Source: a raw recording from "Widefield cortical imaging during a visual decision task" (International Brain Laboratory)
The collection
Widefield calcium recordings of the dorsal cortex from several mice and days, made while head-fixed mice turn a wheel to report which side a grating is on. This excerpt was not chosen for what it shows and may be uneventful.
This movie: 417 frames from 0 to 40.0 s (about 0.1 s apart). Left panel: fluorescence under 470 nm light. Right panel: change from the excerpt's own mean (mid-grey none, white +6%, black -6%), not corrected for blood flow, so calcium and haemodynamic signals are mixed. One contrast is used for the whole movie, set separately for each movie. Mouse line, indicator, scale and orientation are not recorded, so image left/right cannot be assigned to a hemisphere. Trials (grating onset, side, contrast; outcome): 1.0 s left 100%, reward 1.4 s; 4.1 s left 6.25%, reward 11.2 s; 13.9 s left 12.5%, reward 14.9 s; 17.4 s right 6.25%, error 21.7 s; 25.2 s left 25%, reward 26.8 s; 29.6 s left 100%, reward 30.0 s; 32.5 s left 0% (no visible grating), reward 36.4 s; 39.1 s left 25%, reward 39.6 s. Wheel and body movements are not shown.

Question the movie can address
Does fluorescence across the dorsal cortex change over the excerpt, where and when, and does any change bear a consistent relation to grating onsets, rewards or the error?

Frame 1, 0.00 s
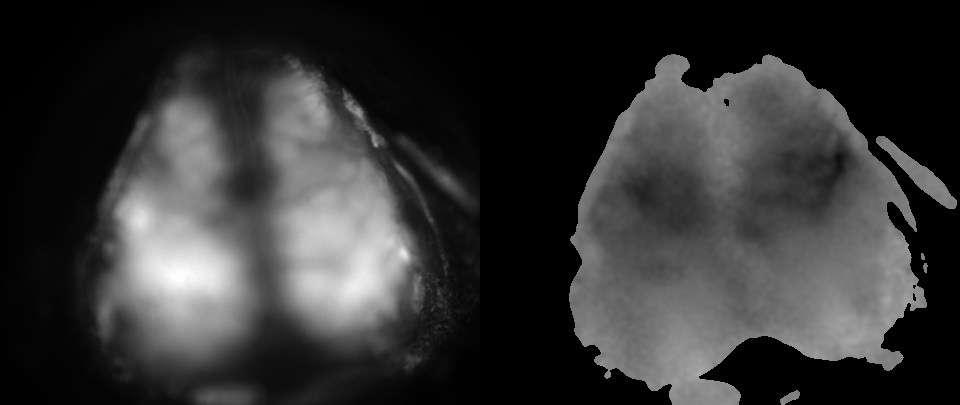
The dorsal cortex of an awake, head-fixed mouse is seen here as two hemispheres divided by the dark midline, where the large sagittal sinus absorbs light. The narrower end is probably frontal and the broader end visual and retrosplenial, although orientation is not recorded. Each point pools calcium signals from many neurons and their processes, mostly in upper layers. When neurons fire, calcium enters and the indicator brightens within a fraction of a second. Active tissue then draws in blood over one to a few seconds, and haemoglobin absorbs both excitation and emitted light, so a later dimming can follow without any fall in firing.

In this task, a lateralised grating should first drive the opposite visual cortex. Wheel turning and licking for reward usually engage motor and somatosensory areas of both hemispheres. Eight trials, including one error, will test whether such responses stand out from ongoing activity.

One second before the first grating, the cortex is not at a uniform baseline. Roughly matching patches in both hemispheres, probably over motor and limb somatosensory cortex, lie several percent below their own mean, while the posterior cortex sits nearer its average. This could reflect quieter sensorimotor neurons while the mouse holds still, or greater blood volume after earlier activity; one frame cannot separate them.

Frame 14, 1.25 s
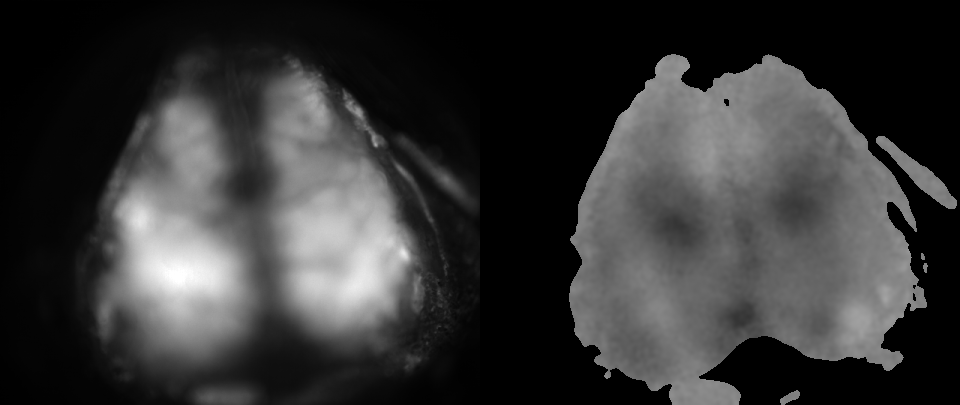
About a quarter of a second after the full-contrast left grating, a posterolateral patch of cortex in one hemisphere brightens. It is absent at 1.06 s and clear at 1.25 s, by which time it has risen by about 2%, while the matching area of the other hemisphere shows only a weak, streak-like rise. Its timing and place suit calcium entry into visual cortex neurons, which would make this the right hemisphere, but one trial cannot settle that. The reward, at 1.4 s, has not yet come.

Before the grating, the midline dims at 0.19 s, partly recovers, then falls past the display limit at 0.58 s and fades back by 1.25 s, while much of the cortex dips more mildly. This follows the sagittal sinus and reverses too fast for ordinary activity-driven blood flow. Venous volume shifting with movement or breathing is possible; a medial neuronal contribution cannot be excluded. The paired sensorimotor patches stay below average but contract medially, so part of that deficit has eased.

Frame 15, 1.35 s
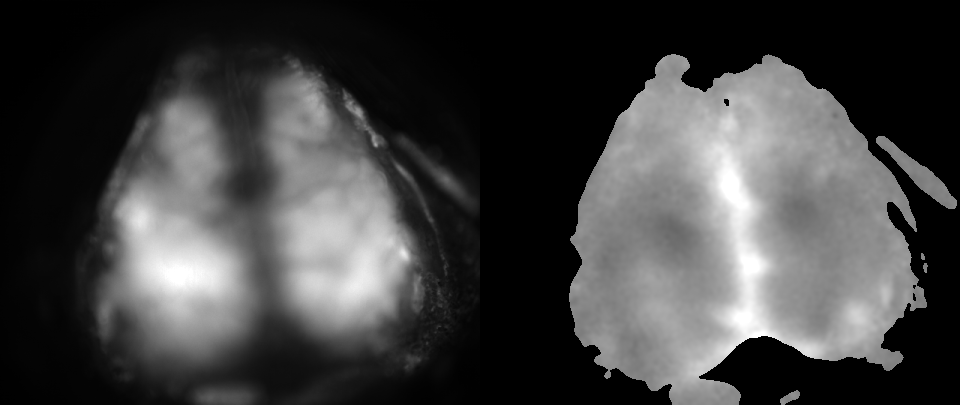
The large venous sinus along the midline, rather than any cortical area, shows the biggest change. It swings from slightly below its mean to beyond +6% in about a tenth of a second and spreads to the dark posterior margin. Neurons in medial cortex could contribute, but the band follows the vessel too closely for calcium entry to be its likely main source, and ordinary activity-driven blood flow is too slow. A quick shift of venous blood, or of the brain in depth, as the mouse turns the wheel is the better explanation: less haemoglobin over the midline would let more light out. In mice that start to run, haemoglobin falls early in the large veins draining to the sagittal sinus (PMC11931294), though this step is abrupt enough to need a mechanical push. Extra light over the whole field is unlikely, because lateral cortex with similar or lower raw fluorescence rises by only about 1%.

Cortex in both hemispheres also lifts, most in frontal and sensorimotor areas, so the shallower deficit in the paired sensorimotor patches cannot be read simply as recovered firing. The posterolateral patch still stands above its surroundings, consistent with a continuing visual response. All this precedes the listed reward time, 1.4 s, though only barely.

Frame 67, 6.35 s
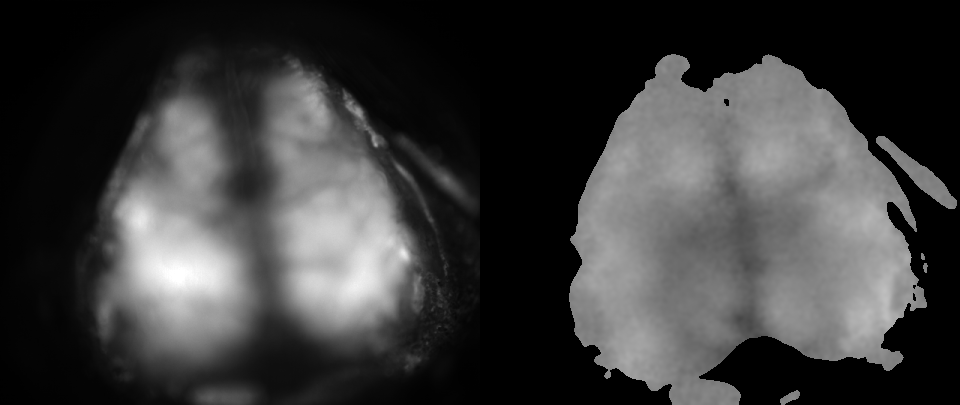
After the reward, the paired sensorimotor areas move from their deficit into clear activation. Patches in both hemispheres stand 3–4% above their mean by 1.92 s and peak above 4% near 2.50 s. They are still near 4% at 2.69 s, when the midline is already below its own mean, so calcium entry is their likely source, perhaps with licking or limb movement. By 3.46 s central cortex has dimmed on both sides, before the next grating; delayed blood inflow or reduced firing would fit.

At 4.52 s, about 0.4 s after the faint left grating, anterolateral frontal cortex brightens in both hemispheres, with a brief midline rise, then fades by about 5.2 s. Bilateral, brief activation suggests orofacial or other movement rather than vision.

The posterior areas, probably visual, then rise together: both exceed +3% near 5.8 s, over a second and a half after onset, and have fallen back by 6.35 s. That delay and symmetry suit arousal, eye movement or attention better than a response to the grating. By 6.35 s paired medial frontal patches stand above a dimmer central and posteromedial cortex, while the trial remains unanswered. No distinct one-sided visual response to the faint grating appears.

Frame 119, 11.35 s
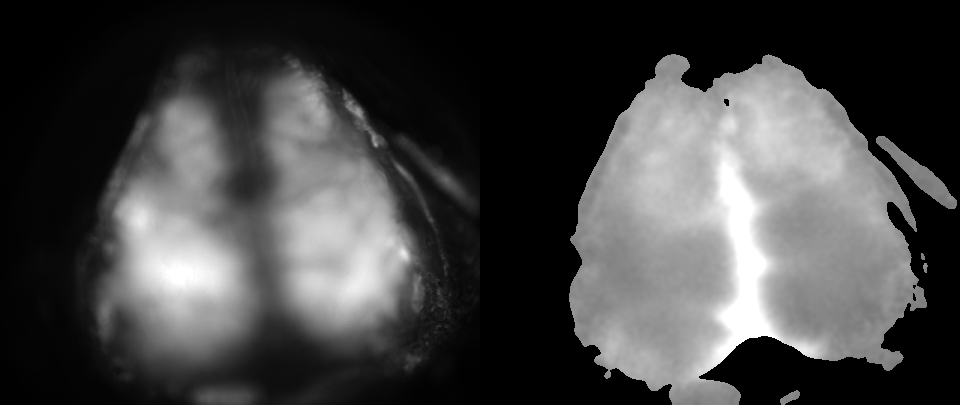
As the mouse finally answers, frontal and probably anterior sensorimotor cortex brighten together in both hemispheres, while more posterior cortex stays nearer its mean. At 11.35 s, about 0.15 s after reward, this fits calcium entry with the wheel turn or licking, although some of the lift may be shared with the midline.

The sinus again flips from strong dimming (10.48 s) to beyond +6%, as around the first reward. That makes a link to response or outcome more likely, through a venous or brain shift; dim lateral cortex hardly changes, so a rise in light over the whole field does not fit. The sinus also dims at 7.21 s with no listed event, so dimming alone does not mark an answer.

During the wait, activity keeps drifting: the cortex is nearly even at 7.98 s, sensorimotor patches dim unequally at 8.85 s, and posterior cortex brightens on both sides by 9.71 s. With no new grating, this probably reflects changing arousal, movement or blood volume, and shows how easily ongoing fluctuations could mimic a visual response.

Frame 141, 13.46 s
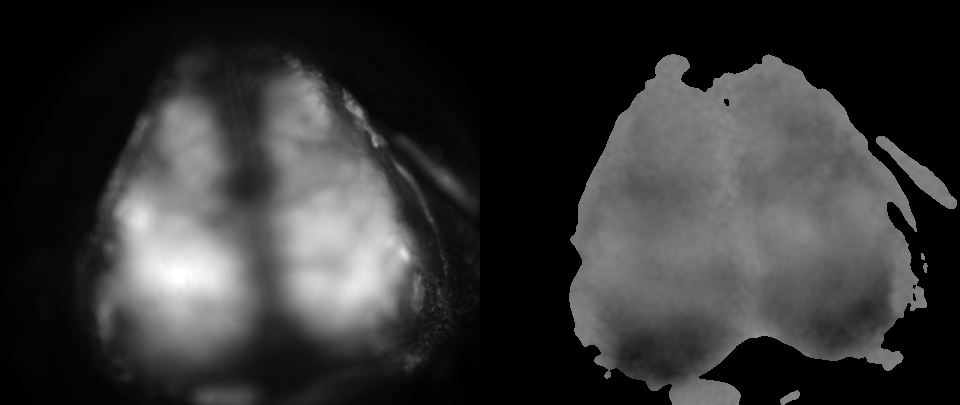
About half a second after reward, the mouse's cortical activity moves back from the frontal areas into two compact patches, probably limb or trunk somatosensory cortex and adjoining motor cortex. One hemisphere's patch leads at 11.73 s. Both stand out at 12.02 s, when the sinus has dropped to or below its mean around them, so these are not spillover from the midline and most likely report calcium entry. They approach the display limit twice, near 11.9 and 12.3–12.5 s, each time as the sinus brightens, and smaller sinus rises recur until 12.98 s. Repeated movement, such as licking or posture changes while the mouse consumes the reward, would fit. The patches fade by 13.46 s; the later one outlasts its partner and spreads anterolaterally. The first reward was also followed by a sensorimotor rise, though a weaker one.

Posterolateral cortex, probably visual, loses brightness in both hemispheres by 11.73 s, recovers partly, then falls further by 13.46 s, before the next grating. The early dip is fast for reward-evoked blood inflow; the later one could combine inflow with reduced visual firing or an arousal change. It leaves an uneven baseline for the next grating.

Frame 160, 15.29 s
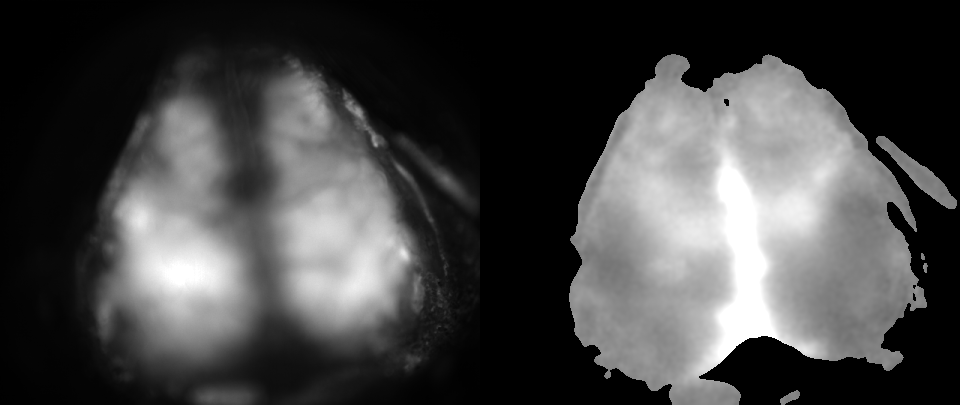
The mouse's visual cortex emerges from its posterior dip around the third left grating (13.9 s), then sensorimotor cortex activates around reward (14.9 s). The posterolateral areas are darkest near 13.65 s, before the grating, are already lighter at 14.04 s, dip again briefly just after it, and reach their mean by about 14.8 s. Recovery occurs in both hemispheres, nearly in step, and neither rises clearly above its surroundings. A weak visual response could be hidden here, but a shared arousal change or fading suppression explains it as well.

At 14.90–15.00 s the sinus and, faintly, anterolateral frontal cortex brighten. By 15.29 s matching central patches, probably limb motor and somatosensory cortex, also stand out, while lateral posterior cortex stays near its mean. That selectivity favours calcium entry with wheel turning or licking.

The sinus now surges around all three rewards, and here it pulses three times between 14.90 and 15.38 s. This time it starts near its mean, so a preceding deep dimming is not required. Whether answer, reward or movement drives it remains unresolved, but pulses that repeat favour movement.

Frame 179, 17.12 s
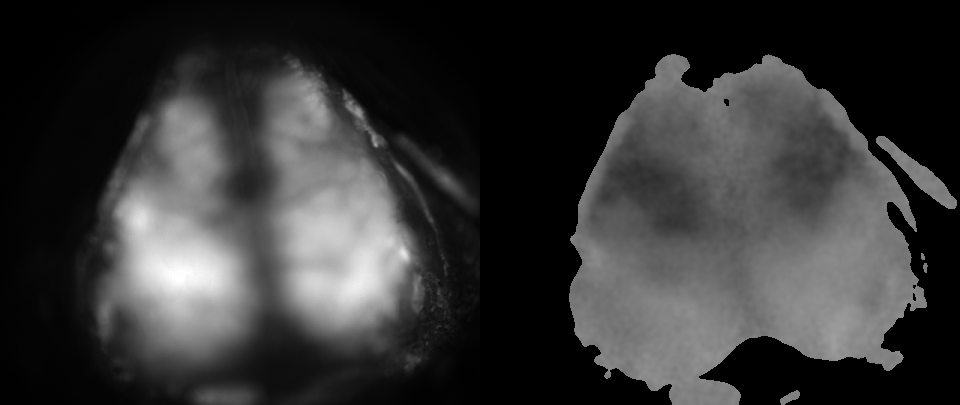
The mouse's paired sensorimotor areas hold a bilateral activation for about a second and a half after reward, then fall below their mean before the next grating. The patches stay bright at 15.58 s, when the sinus is dark, and at 15.87 s, when it is again beyond +6%, so they most likely report calcium entry in neurons, perhaps with licking or limb movement. They fade by 16.54 s and are lost by 16.83 s.

By 17.12 s matching deficits overlap these areas but sit slightly more anterolaterally, while posterior cortex is near its mean. Delayed blood inflow would fit the timing, since this anterolateral cortex had been 3–5% above its mean until about 16.2 s; lower firing may contribute. The standard version of this task requires a still wheel before each grating (PMC8137147), so the mouse is probably quiet now; a similar deficit preceded the first grating.

The sinus pulses again at 15.67, 15.87 and 16.15 s, up to more than a second after reward, so its surges are not tied to the answer itself; repeated movement, such as licking, fits better.

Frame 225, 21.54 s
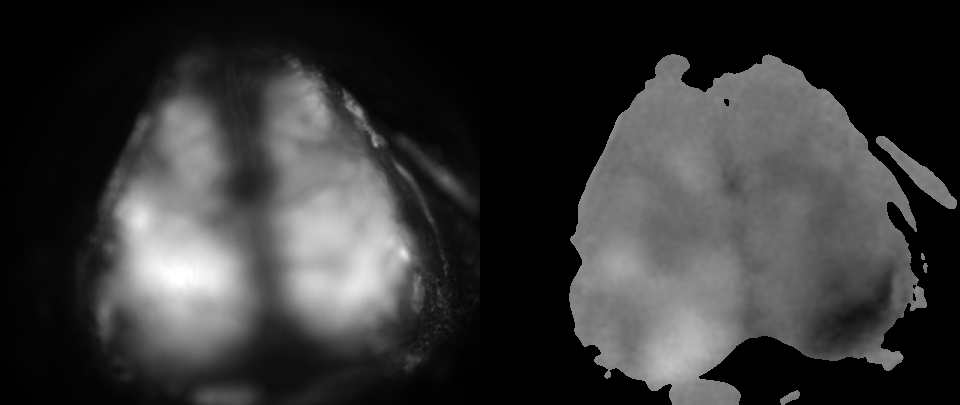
The mouse's posterior cortex, probably visual and neighbouring retrosplenial areas, fluctuates strongly while the faint right grating goes unanswered. About half a second after onset (17.88 s), medial cortex beside the sinus and both posterior areas dim, with no one-sided brightening to suggest a visual response. By 18.56 s most of this has eased.

At 19.81–19.90 s the sinus brightens by over 4% and frontal cortex lifts by about 2% on both sides, with a milder, unequal sensorimotor lift. No grating or outcome is listed here, and it comes nearly two seconds before the answer, so this pattern can accompany a movement that does not end the trial.

Posterior cortex then brightens in both hemispheres by 20.77 s, over three seconds after onset. A change in arousal, attention or eye position could synchronise these areas; calcium entry is likely, since the sinus is by then back at or below its mean.

By 21.54 s the hemispheres diverge: one retains posteromedial brightness, while the other's posterolateral cortex falls well below its mean. Blood inflow might contribute, but the partner's persistence suggests unequal firing too. The same spot dimmed at 19.33 s, so this is not specific to the coming error at 21.7 s, and the frontal cortex is not yet clearly activated.

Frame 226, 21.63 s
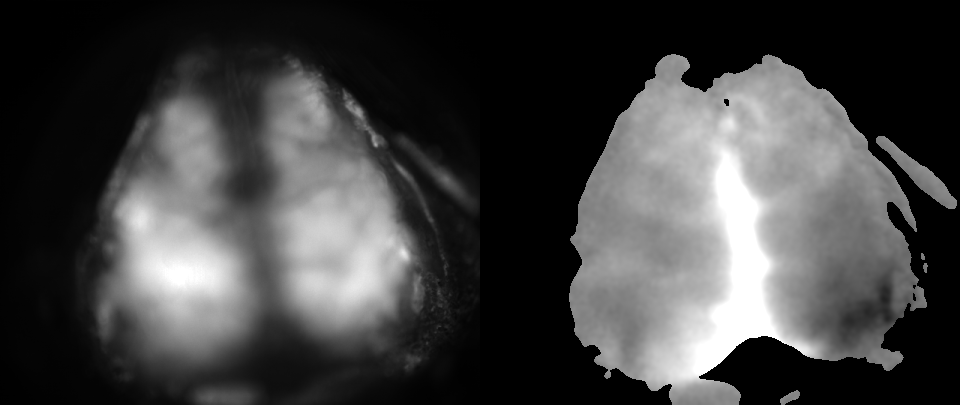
As the mouse commits its error, the venous sinus surges beyond +6% within about a tenth of a second, roughly 0.07 s before the listed outcome (21.7 s). The surge has now accompanied all four answers, including this unrewarded one, so reward and its consumption are not required. Wheel turning that shifts venous blood or the brain could explain it, but surges almost a second after the third reward and during the present wait show it is not unique to answering.

Frontal cortex in both hemispheres also lifts by about 3%, as does the central sensorimotor cortex by somewhat less, while lateral and posterolateral areas change little. Calcium entry in motor neurons during the turn is plausible. Frontal tissue is far brighter in raw fluorescence than the lateral cortex that hardly changes, so light spread over the field cannot explain the frontal lift; some of it may still be shared with the midline shift.

The one-sided posterolateral deficit becomes shallower but persists, so the unequal state of the two visual areas probably outlasts the answer. No error-specific cortical pattern can be identified yet.

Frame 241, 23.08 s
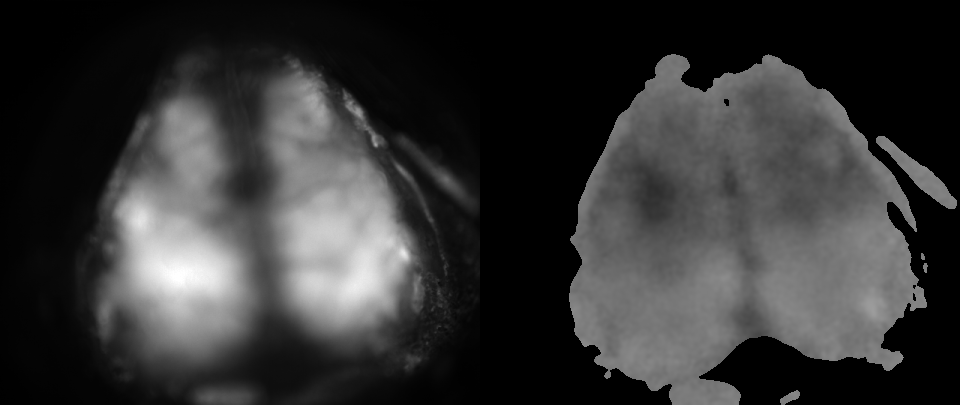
The mouse's sensorimotor cortex activates in both hemispheres just after the error. At 21.92 s, about 0.2 s after the outcome and with the sinus no longer bright, matching patches stand out, probably over limb motor and somatosensory areas. The stronger one, on the side of the posterolateral deficit, starts as a compact anterolateral focus and extends medially and posteriorly by 22.31 s, outlasting its partner. This fits calcium entry with an uneven limb or postural movement. Without reward, drinking is not needed for such activation. The standard task plays a noise burst on errors, so a reaction to sound is also possible.

Both patches fade by 22.60 s and turn into deficits by 22.88–23.08 s. Delayed blood inflow fits the timing, but the weaker activation leaves the deeper deficit, so reduced firing as the mouse quietens probably contributes.

Posterior cortex dims on both sides by 22.12 s, then recovers near its mean as sensorimotor activity falls. The visual areas' imbalance therefore outlasts the error only briefly.

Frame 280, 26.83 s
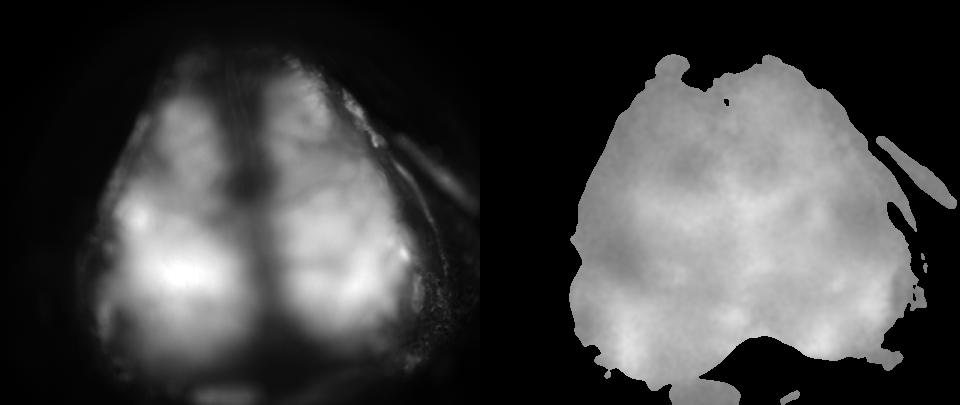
The mouse's visual cortex is already fluctuating before the 25% left grating, which hides any simple response to it. Both posterolateral areas dim sharply by 23.65 s, remain low at 24.33 s while lateral, probably somatosensory, cortex brightens, and then recover to stand above central cortex by 25.00 s, before onset (25.2 s). At 25.58 s both are dim again, without one-sided brightening. Shared arousal changes or suppression are likely; the rapid reversals argue against ordinary blood inflow alone.

The sinus surges at 25.77–25.96 s, about a second before reward, and again at 26.15 s, when frontal and sensorimotor cortex brighten with a compact focus stronger in one hemisphere. This suggests calcium entry as a movement begins, possibly early wheel turning. The sinus then falls below its mean at 26.73 s and jumps by almost 6% in a single frame to 26.83 s, just at the reward (26.8 s). So a fresh surge begins with the outcome, but the earlier ones show that movement before it is enough.

By 26.83 s the visual areas are bright on both sides, having risen since about 26.4 s. Arousal, or the grating moving toward the centre as the wheel turns, could contribute; reward itself is too recent.

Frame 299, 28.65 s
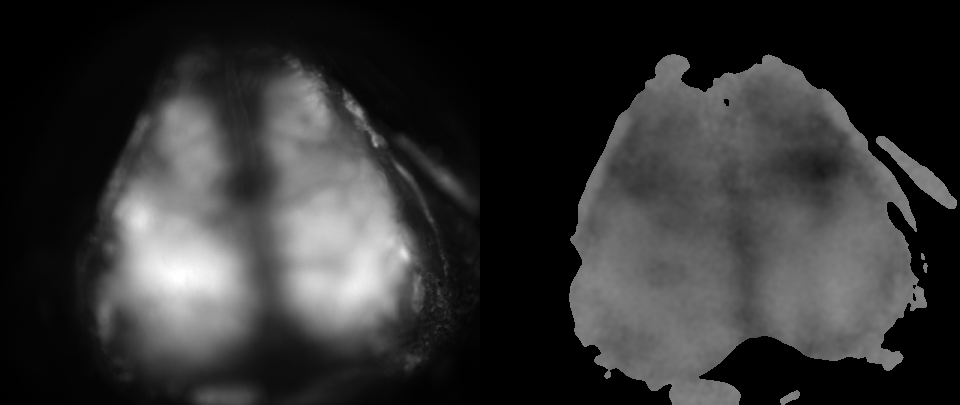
After the reward (26.8 s), the mouse's sensorimotor cortex activates strongly in both hemispheres, as it has to some degree after every outcome so far, including the error. The patches emerge by 26.92–27.12 s, together with a renewed sinus surge, and strengthen by 27.50 s. They remain prominent at 27.69 s, when the sinus has lost its surge, so calcium entry with licking or limb and postural movement is their likely source. Posterior brightness fades at 27.12 s in one hemisphere and by 27.69 s in the other, so that rise was brief.

Activation fades by 28.08 s. By 28.65 s both hemispheres carry deficits anterolateral to the former patches, deeper on one side, much as after the third reward. That anterolateral cortex had itself been about 3–4% above its mean until about 27.6 s, so blood inflow arriving a second later fits, perhaps with reduced firing as the mouse quietens. A small spot behind one patch seems to follow the same reversal, but it coincides with the brightest raw fluorescence, near the top of the recorded range, and is not safe evidence. The next grating will again meet an uneven baseline.

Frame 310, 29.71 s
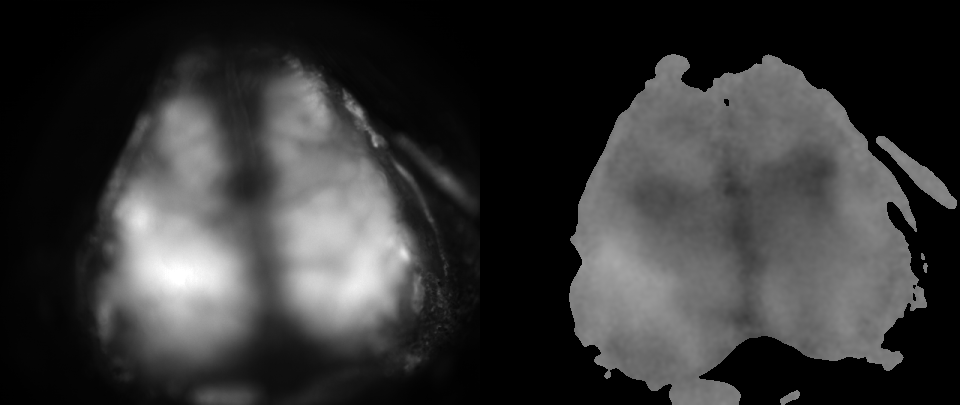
The mouse's posterior cortex goes through another quick dip and recovery before the full-contrast left grating (29.6 s). Both posterior margins dim by 28.85 s, and one hemisphere develops a compact posterolateral deficit, probably in visual cortex, at 29.04–29.23 s, while a strip beside the sinus stays brighter. The dip eases by 29.33 s and is gone by 29.52 s. So rapid and local a reversal suggests a brief fall in visual firing, perhaps with arousal or eye movement, rather than blood inflow alone.

The paired frontal and sensorimotor deficits deepen and spread at 28.85 s, then shrink to central patches. This lasting component may combine quieter neurons with residual blood volume.

At 29.71 s, only about 0.1 s after onset, an oblique posterolateral band is bright in the hemisphere opposite that compact deficit. It was already visible before onset, so the grating cannot have started it, and its slight strengthening is too early and small to call a visual response. No sinus surge has begun; the sinus dims slightly.

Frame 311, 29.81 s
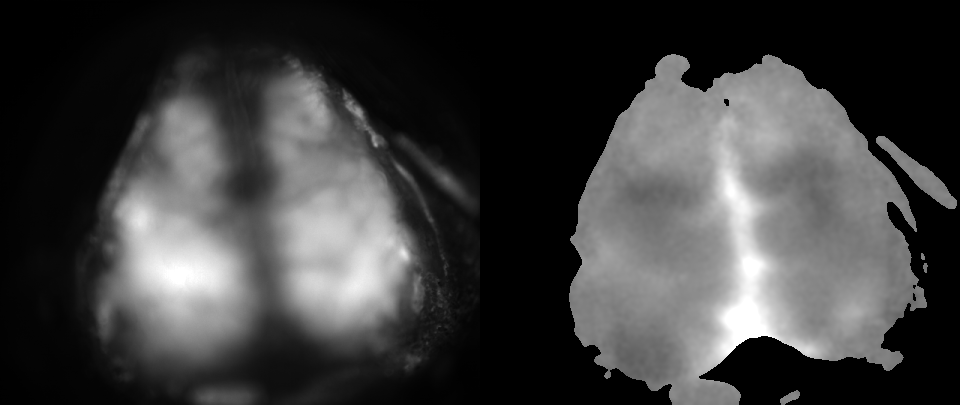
About 0.2 s after the full-contrast left grating, the mouse's two visual areas change in opposite directions. A posterolateral patch brightens by about 1.5% in the hemisphere that held the compact deficit, while the matching area and the oblique band on the other side do not rise. A rise shared by the whole cortex cannot explain this. The two sides were level within about half a percent just before, so recovery from the earlier dip does not account for it either. The patch's side, its delay of 0.2–0.3 s and the nearly 2% imbalance it creates all match the response to the first full-contrast grating. Calcium entry in visual cortex driven by the grating is therefore the likely cause. In a similar wheel task, stimuli first activate the opposite visual cortex and wide bilateral activity follows when the mouse moves (PMC8324299), so this is probably the right hemisphere.

The sinus goes from slightly dim to near +5%, and locally beyond +6%, in one frame, 0.2 s before reward (30.0 s), so reward cannot cause it. An early wheel turn moving venous blood or the brain would fit. Frontal cortex lifts mildly on both sides, but the paired sensorimotor deficits persist, only shallower, so the strong sensorimotor activation seen after earlier outcomes has not begun.

